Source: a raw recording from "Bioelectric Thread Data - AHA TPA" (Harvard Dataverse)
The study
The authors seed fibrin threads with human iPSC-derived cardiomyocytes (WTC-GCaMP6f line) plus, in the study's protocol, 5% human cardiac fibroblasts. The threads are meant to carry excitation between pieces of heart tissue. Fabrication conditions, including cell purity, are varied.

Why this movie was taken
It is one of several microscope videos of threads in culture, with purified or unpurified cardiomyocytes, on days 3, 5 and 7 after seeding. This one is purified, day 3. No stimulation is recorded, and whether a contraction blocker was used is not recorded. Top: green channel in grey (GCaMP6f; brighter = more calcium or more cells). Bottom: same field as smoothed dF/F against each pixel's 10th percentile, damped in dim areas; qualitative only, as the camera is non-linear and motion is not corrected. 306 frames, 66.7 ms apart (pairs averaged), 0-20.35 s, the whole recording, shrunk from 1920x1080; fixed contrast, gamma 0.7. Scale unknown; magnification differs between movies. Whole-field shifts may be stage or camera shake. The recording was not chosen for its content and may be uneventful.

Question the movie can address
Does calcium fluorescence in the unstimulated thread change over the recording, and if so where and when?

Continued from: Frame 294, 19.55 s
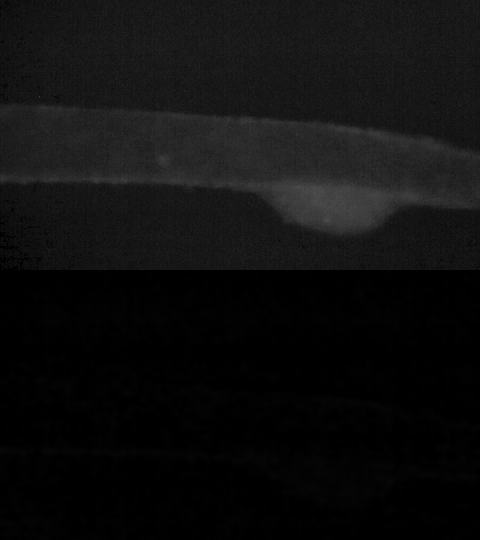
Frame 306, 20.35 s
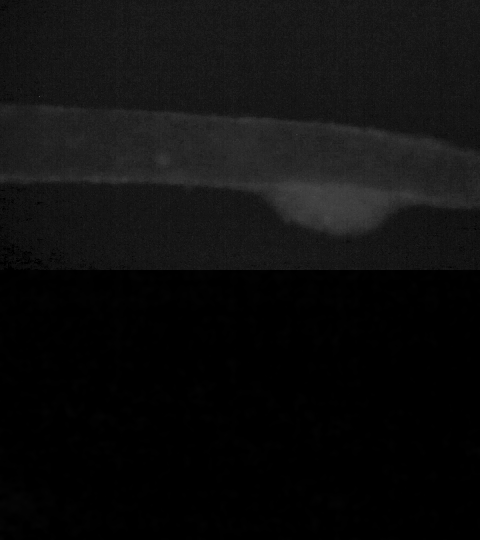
The cardiomyocytes are back in diastole, with calcium at its pre-beat level throughout the coat and clump. The last traces of dF/F along the margins and in the clump fade between 19.55 and about 19.9 s, so the visible transient lasted roughly 3 s, though GCaMP6f's slow unbinding stretches its tail. No afterbeat or local flash follows, so the exchanger current probably never brought these cells back to threshold.

The margins leave no residual edge signal in dF/F, so the thread has settled close to its resting position. It was still through the whole rest, moved only during this beat, first away from the clump's side and then further the other way, and came home as calcium recovered. That timing makes contraction and elastic recoil the likelier explanation, without strictly excluding stage movement.

The recording therefore holds one apparently spontaneous beat in 20.35 s, shared by clump and coat. By day 3 this tissue is excitable and probably coupled, but its pacemaking is slow or sporadic; neither rhythm nor conduction velocity can be measured here.

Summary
Human iPSC-derived cardiomyocytes coat the fibrin thread and form a thick clump on one flank. They stayed in diastole for about 16.9 s, with flat GCaMP6f fluorescence, then fired once. Calcium rose throughout coat and clump between 16.88 and 16.94 s, as expected if an action potential opens L-type channels and triggers store release. No travelling front was resolved, so the cells are probably coupled by gap junctions; one small coat patch near the clump ran about 0.1 s late.

Calcium climbed for most of a second, peaked near 17.8-18.0 s, then fell without a second rise as, presumably, SERCA and sodium-calcium exchange cleared it. The last traces faded by about 19.9 s, and the tissue was at rest at 20.35 s. The thread, still until then, shifted about 2% of its width away from the clump's side as calcium rose, then swung about 6% the other way as calcium fell, and returned, probably through contraction and fibrin recoil. The tissue is therefore excitable and able to recover, but its pacemaking is slow or sporadic.

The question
Yes: calcium fluorescence changes, as one transient in coat and clump together. It begins between 16.88 and 16.94 s, peaks near 17.8-18.0 s and ends by about 19.9 s. The flat frames at 0.00 and 13.01 s, the bright one at 17.81 s, the partial recovery at 18.68 s and the return to rest at 20.35 s show this.

The movie answers clearly whether, where and when visible calcium changes. It answers only partly where activation began, because all regions start within about a frame and the origin could be outside the field. Peak size is unreliable because the clump saturates. One event gives no rhythm, and weak single-cell activity could be missed.

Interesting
1. One beat in 20 s. Two other threads of this dataset beat every 4.5 s (unpurified, day 3) and 7.3 s (purified, day 5), and fibrin heart tissues from human stem cells began coherent beating only 5-10 days after casting (PMC3197640). Pacemaker current may be weak, loaded by resting neighbours, or suppressed by recent seeding or cool medium. The long rest is clear within this recording; the cause is a guess. Minutes-long recordings at controlled temperature, with pacing and on days 3, 5 and 7, would test this.

2. A slow transient: about 0.9 s to peak, 1.3 s at half height in the coat, with traces to 3 s. This could reflect a prolonged action potential, immature release and weak removal. Filling of stores during the long rest is probably not the main cause, since the two threads beating every 4.5-7.3 s also take 0.5-0.7 s to peak and 0.8-1.1 s at half height. GCaMP6f stretches all of these. Voltage dye with a faster calcium indicator, at several pacing intervals, would separate the causes; caffeine pulses would test store content.

3. Two-phase movement that lags calcium. The thread lay away from the clump's side at 17.41 s, crossed its resting position near 17.9 s and was furthest toward the clump's side at about 18.35 s, roughly half a second after the calcium peak. This fits force outlasting calcium with an uneven pull around the thread. The purified day 5 thread makes a similar two-phase swing with both of its beats, so chance shake is unlikely; why the direction reverses is a guess. Tracking the thread against fixed beads, with and without blebbistatin, would test this.

